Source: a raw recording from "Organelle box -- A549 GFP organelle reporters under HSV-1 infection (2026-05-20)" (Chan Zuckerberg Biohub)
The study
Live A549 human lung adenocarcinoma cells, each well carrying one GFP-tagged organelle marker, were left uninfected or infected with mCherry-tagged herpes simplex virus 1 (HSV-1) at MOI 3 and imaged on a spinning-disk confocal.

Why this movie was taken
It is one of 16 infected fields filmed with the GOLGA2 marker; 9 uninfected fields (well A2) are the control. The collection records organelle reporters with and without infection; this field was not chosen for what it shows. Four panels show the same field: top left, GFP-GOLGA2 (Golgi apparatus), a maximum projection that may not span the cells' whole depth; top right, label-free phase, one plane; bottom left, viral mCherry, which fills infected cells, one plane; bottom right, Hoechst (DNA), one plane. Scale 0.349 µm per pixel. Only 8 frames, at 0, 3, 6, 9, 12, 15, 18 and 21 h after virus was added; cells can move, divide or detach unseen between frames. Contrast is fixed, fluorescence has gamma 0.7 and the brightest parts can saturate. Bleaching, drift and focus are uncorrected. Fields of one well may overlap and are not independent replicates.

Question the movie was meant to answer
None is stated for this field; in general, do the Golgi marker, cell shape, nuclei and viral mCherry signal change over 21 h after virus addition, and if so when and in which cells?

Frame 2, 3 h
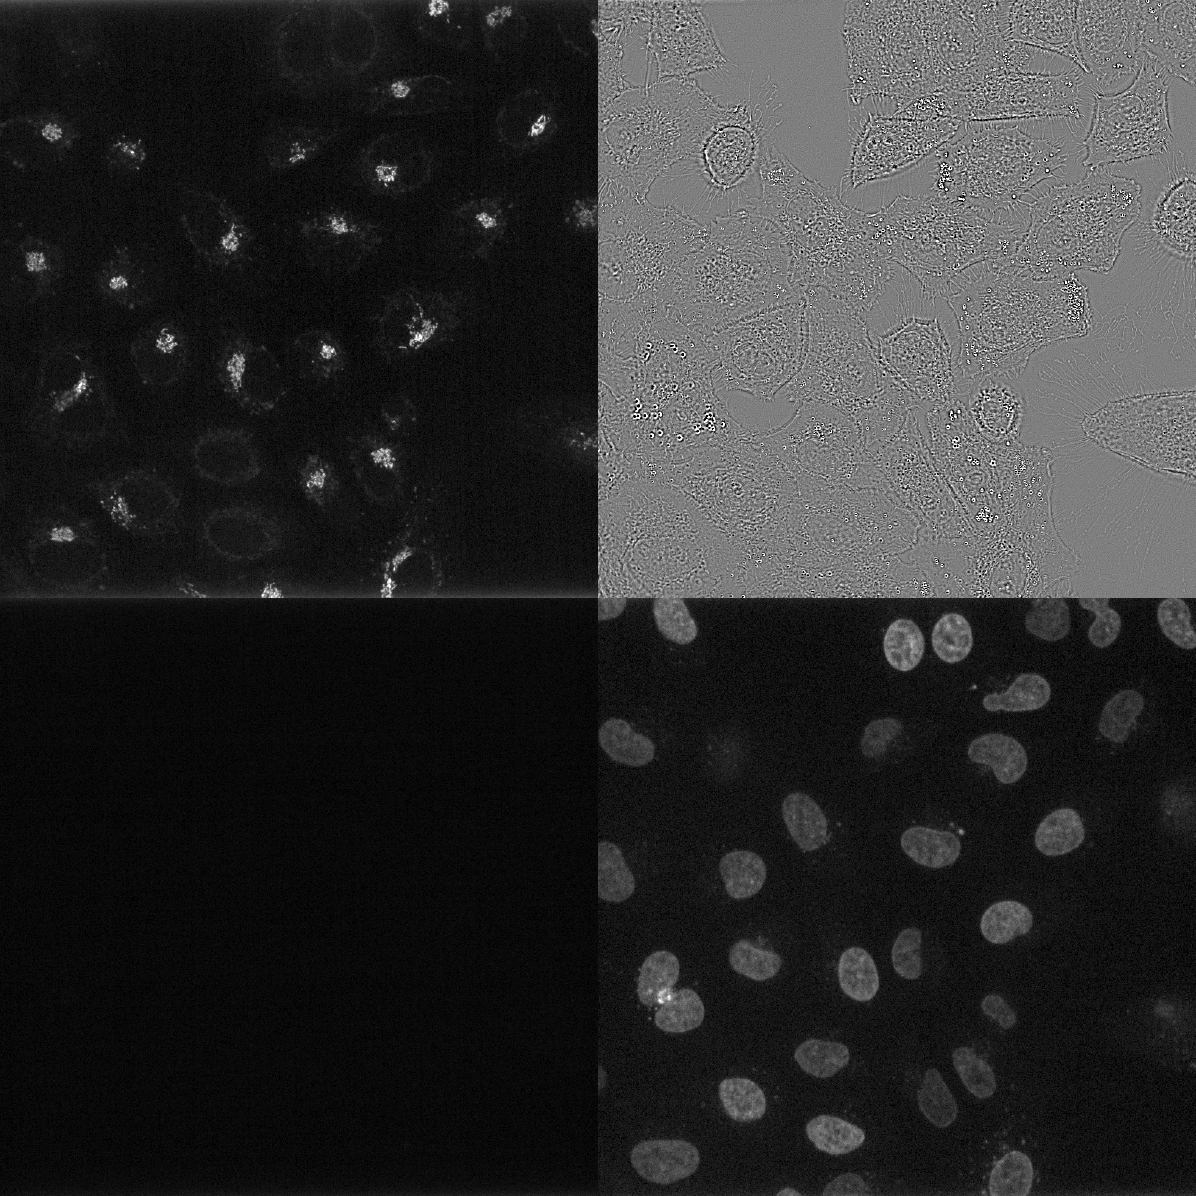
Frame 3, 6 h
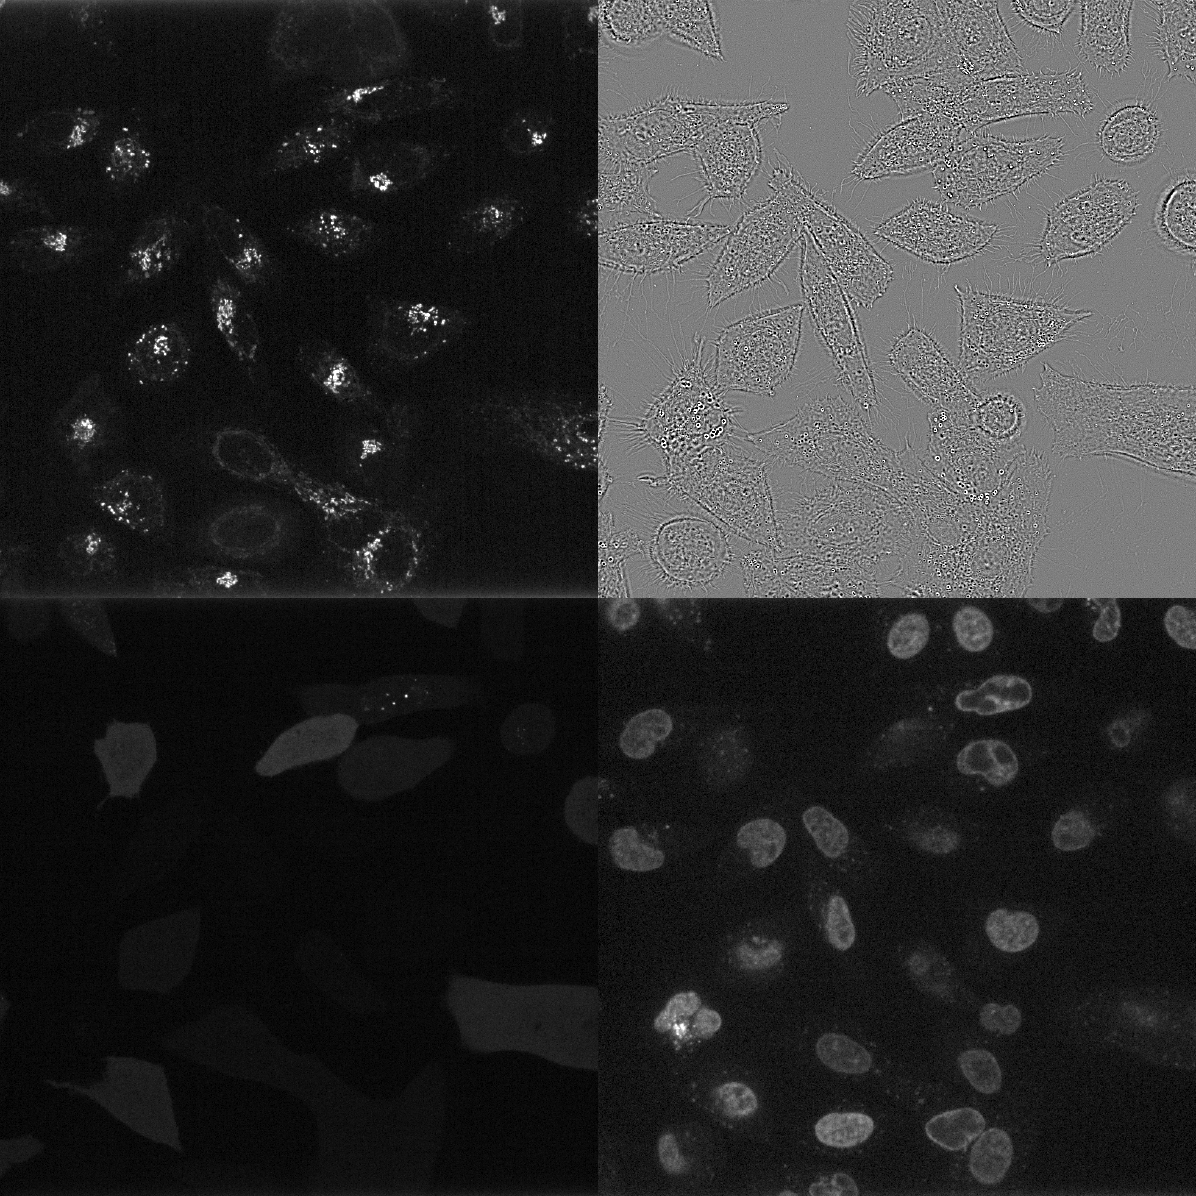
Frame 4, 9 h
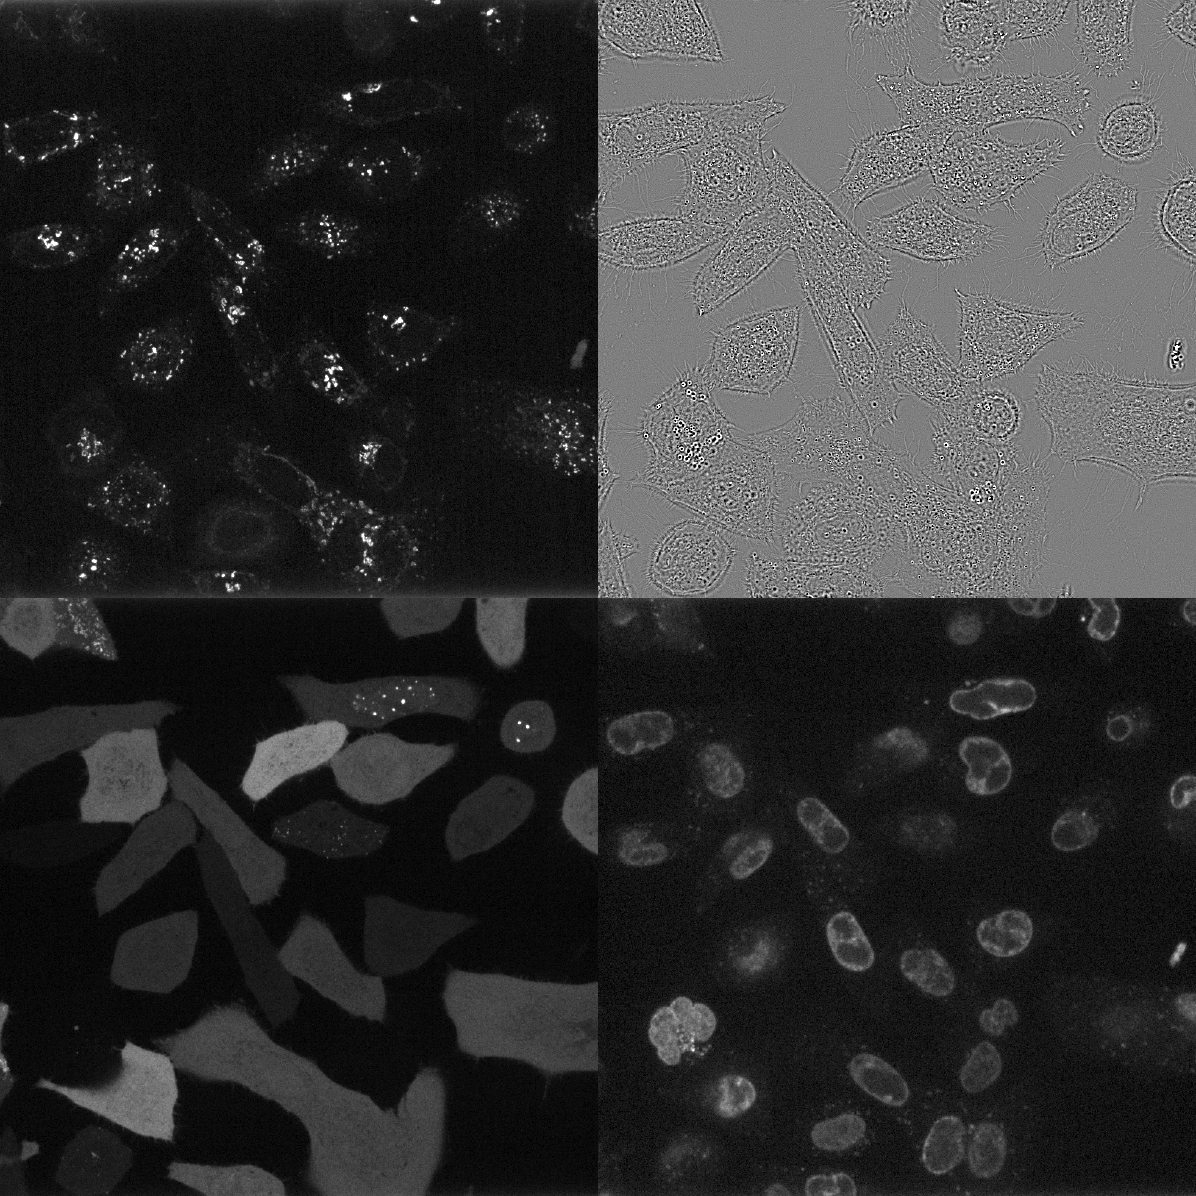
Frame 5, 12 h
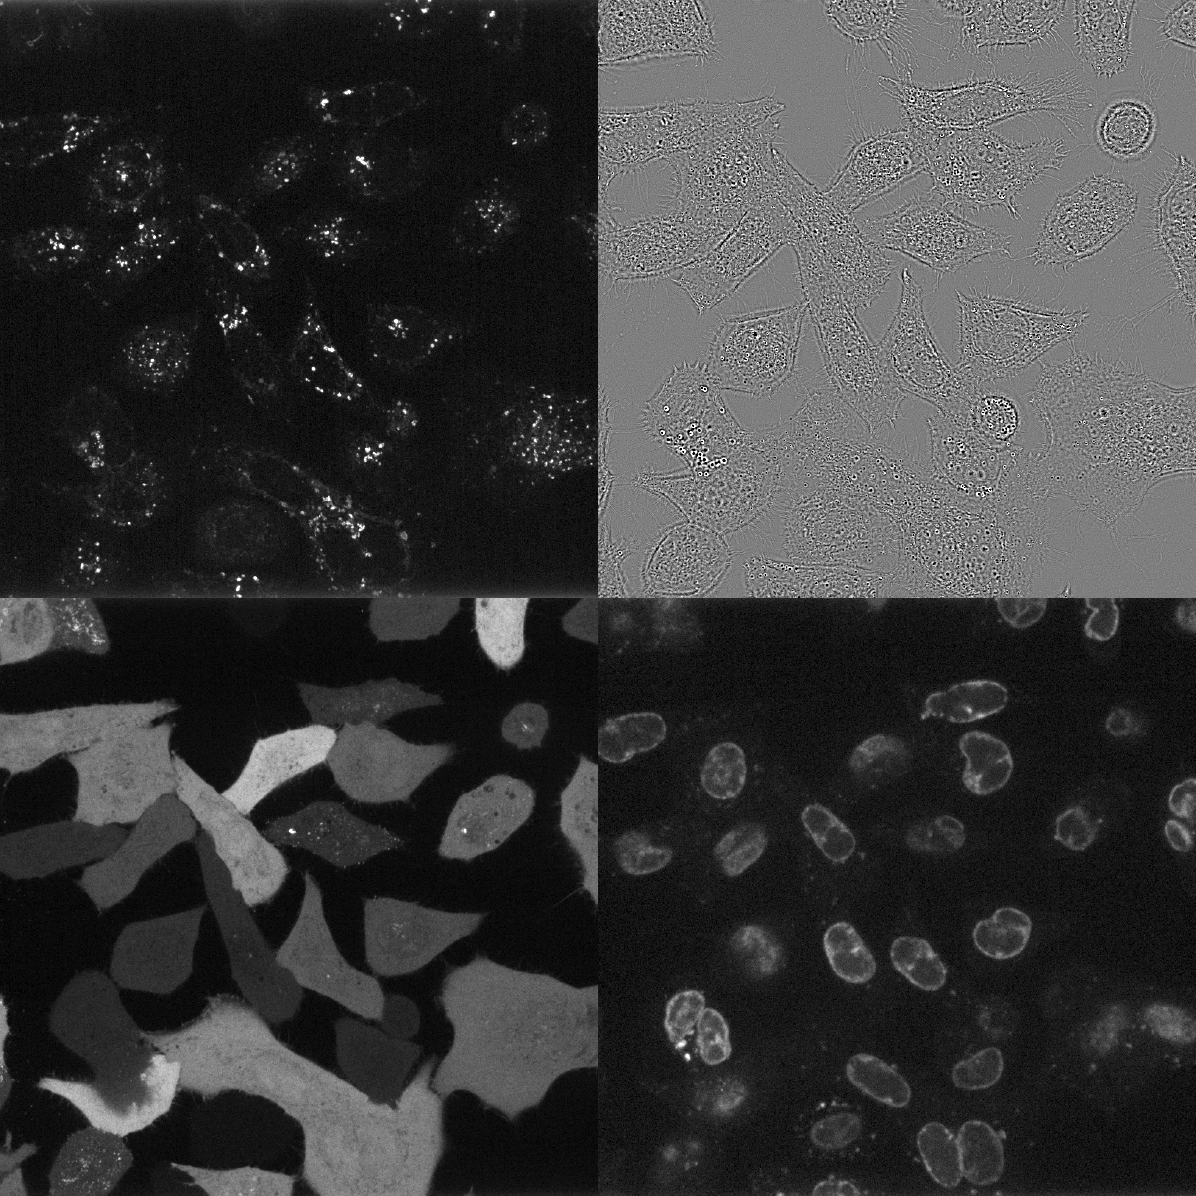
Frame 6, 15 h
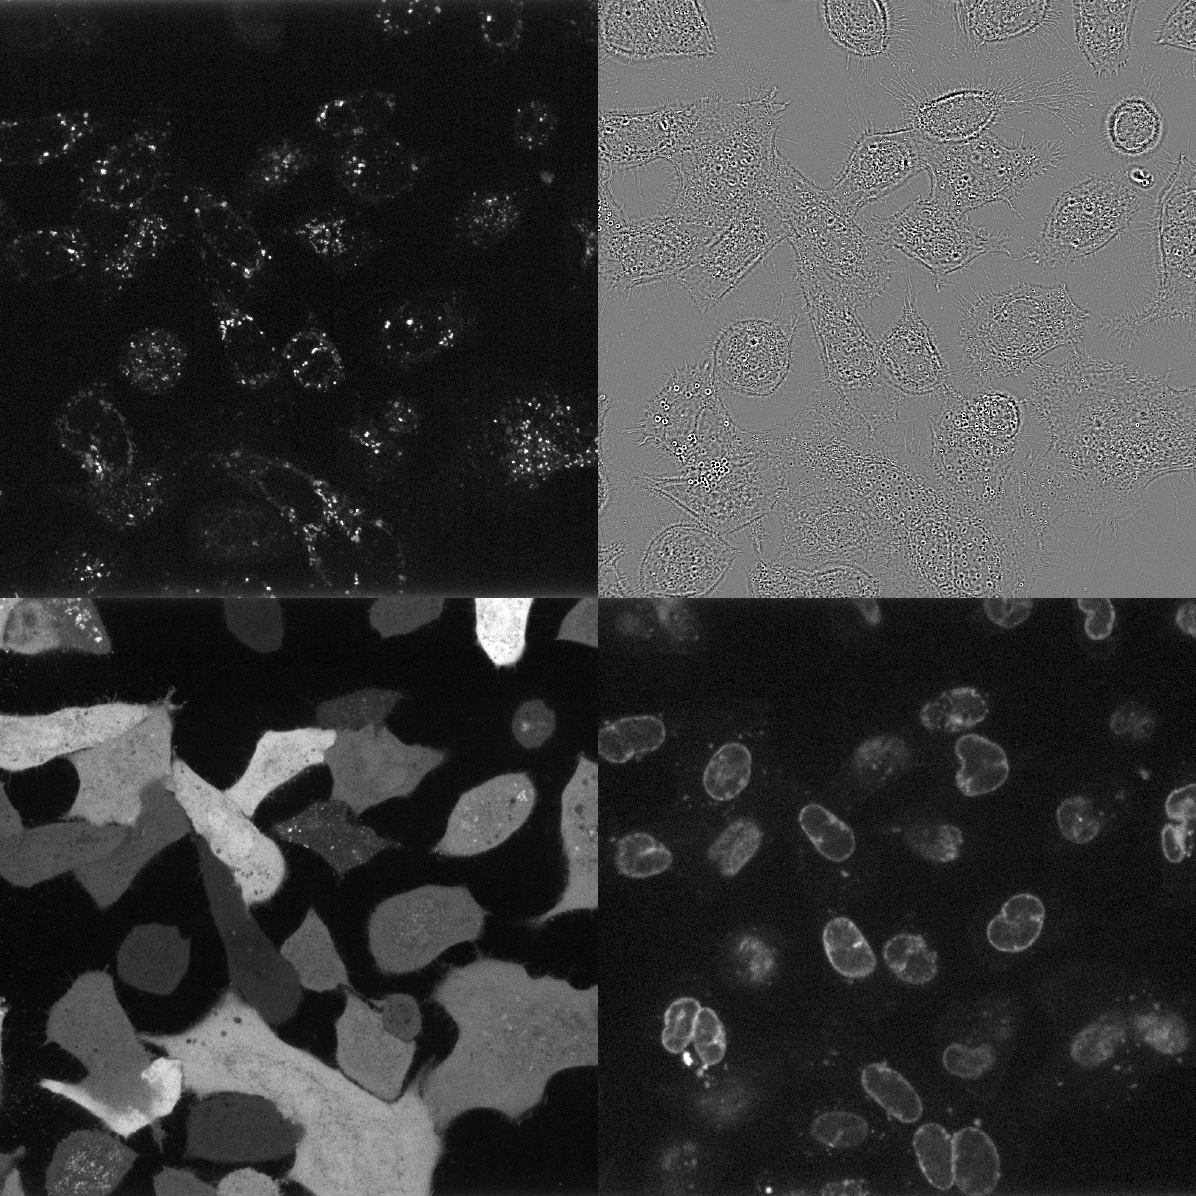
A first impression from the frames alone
Probable early syncytium from cells that were separate at 3 h. Three nuclei share even mCherry from 6 h, although at 3 h they lay in cells with visible borders and unequal GOLGA2. Bright GOLGA2 puncta later surround the nucleus from the formerly weak cell, which suggests mixing of Golgi material. Fusion would fall at a time when mCherry is only faint. Many wild-type HSV-1 strains fuse cells poorly in culture, so a local fusion event, a syncytial variant or fusion from without by input virus would each be notable. The merging was not seen.

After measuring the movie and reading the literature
Herpes-infected lung cells appear to fuse early
Three neighbouring lung cells that looked separate three hours after herpes virus was added appear as one three-nucleus cell by six hours, and mergers of the same kind appear in two other fields of the same infected well.

What could not be tested comes first: there is no membrane label, no frame between 3 and 6 h, no blocking of viral proteins and no virus sequence. Fusion is therefore inferred.

The first reader suspected that a three-nucleus cell formed by fusion. At 3 h two of its cells have their own compact Golgi and the third a weak haze; the outer nuclei are 77 µm apart. The border between the weak cell and its neighbour could not be established. From 6 h all three nuclei lie in one mCherry body, and two of them close from 41 to 16 µm. Brightness ratios across the body are 1.04-1.06 at 9-18 h, against 1.18-5.10 in ten measurements on five pairs judged unfused. A touching neighbour keeps a clear step.

Some measurements go against this. Another neighbour reaches a ratio of 1.18 while still bordered, so similar brightness is not proof. Neighbouring pairs match within 10% in 5-16% of cases, more than distant pairs at 12-15 h, so the earlier chance estimate of 0.002-0.005 was too favourable. A profile through the trio dips at 18 h. The automatic count of touching nuclei did not separate infected from control fields.

Similar mergers appear in two of three other infected fields, all from one well. Of eight candidates picked by eye, four keep a ratio of 1.10 or less throughout, one reaches 1.07 later, and three stay equivocal. In B_2_2 a cell still dark at 6 h joins a pair afterwards. In the two uninfected fields I saw no merging of cells with separate Golgi, and one touching pair kept both Golgi for 15 h. But one control binucleate cell later shows three nuclei around one Golgi, probably after division, so multinucleation alone is not specific.

Golgi puncta beside the weak cell rise to six, against two at a comparison cell. Golgi mixing is possible, not shown; the projection could overlay material.

Fusion is the best explanation, about 85%. Infection as the cause is about 80%. Newly made viral glycoproteins are favoured over incoming virions at about 60%, because cells were unmerged at 3 h and joining continued.

No paper accompanies the data. Syncytial variants are well known; the nearest paper opened, PMC5962101, calls fusion rare in ordinary infection and induces it with a drug. PMC12499918 shows gK mutants fusing cells at entry. What remains new is modest: time-lapse timing in A549 cells with a Golgi marker.

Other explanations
1. Separate touching or overlapping cells with similar mCherry: about 8%. For: E does reach 1.18 while bordered; neighbours match more often than distant pairs at 12-15 h; 6 h signal faint. Against: trio ratio 1.04-1.06, no visible border, nuclei converge.
2. Some of the three nuclei already shared a cell at 3 h: for A-B about 15%, compatible with fusion to C; for all three under 5%. For: A-B border unclear; binucleate cells exist in control A_2_8 and in B_2_8 at 0 h. Against: A-C 77 µm, B and C have separate Golgi.
3. Multinucleation by division: about 2% for the trio. For: in control A_2_8 a binucleate cell is out of focus or rounded at 12 h and shows three nuclei around one Golgi at 15 h, so multinucleation alone is not specific to infection. Against: the trio's nuclei are present throughout.
4. Fusion by input virions: about 25%. For: first mergers precede 6 h. Against: unmerged at 3 h and later joining. No inhibitor.
5. Puncta near A come from its own reporter: about 40%. D gains fewer (2 against 6 at 21 h), but is one cell, infected later.
6. Syncytial variant or ordinary virus in permissive cells: cannot tell.

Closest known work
Nearest: PMC5962101 (opened in passages). HSV-1 syncytia, some tests at MOI 3, scored at 12-18 h; drug window around 4-6 h; gK, UL20, UL24 and gB variants named; says fusion rarely occurs in HSV-1 infections. Differs: wild type needed salubrinal; fixed or flow endpoints; no A549 in passages returned.
PMC12499918 (opened in passages): syncytial variants in Vero; gK mutants fuse cells at entry despite foscarnet. Same: early fusion. Differs: selected mutants, Vero.
PMC3003269 (opened in passages): fusion from without, ANG path gB. Differs: virion-driven.
PMC7948757 (opened in passages) and PMC9262197 (opened in passages): Golgi fragmentation by HSV-1; passages returned do not mention syncytia.
PMC10892784 (abstract only): hyperfusogenic ANG.
Left as new: 3 h time-lapse timing in A549 with a Golgi marker.

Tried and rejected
Automatic touching-nuclei count: does not separate infected from control, where touching also rises with crowding; it gives no support. Phase-texture profile: inconclusive. Puncta counts in checks: contaminated for D, replaced by a check. Independent-nuclei null: too favourable, supplemented by neighbouring pairs. Brightness ratio as proof: rejected alone, because E reaches 1.18 unfused and three B_2_8 candidates end at 1.22-1.38. B_2_12: no clear merger.
Artefacts: mCherry and Hoechst are single planes, so projection did not make the shared body; overlap out of plane is not excluded. GFP is a maximum projection, so the Golgi strand could be overlap in depth. Gamma was undone with an assumed exponent and background; downsizing could blur a thin border, but D's and E's remain visible. Saturation and drift do not explain it. Bottom-edge glow affects C at 0-3 h mCherry (16-20), which was not used.

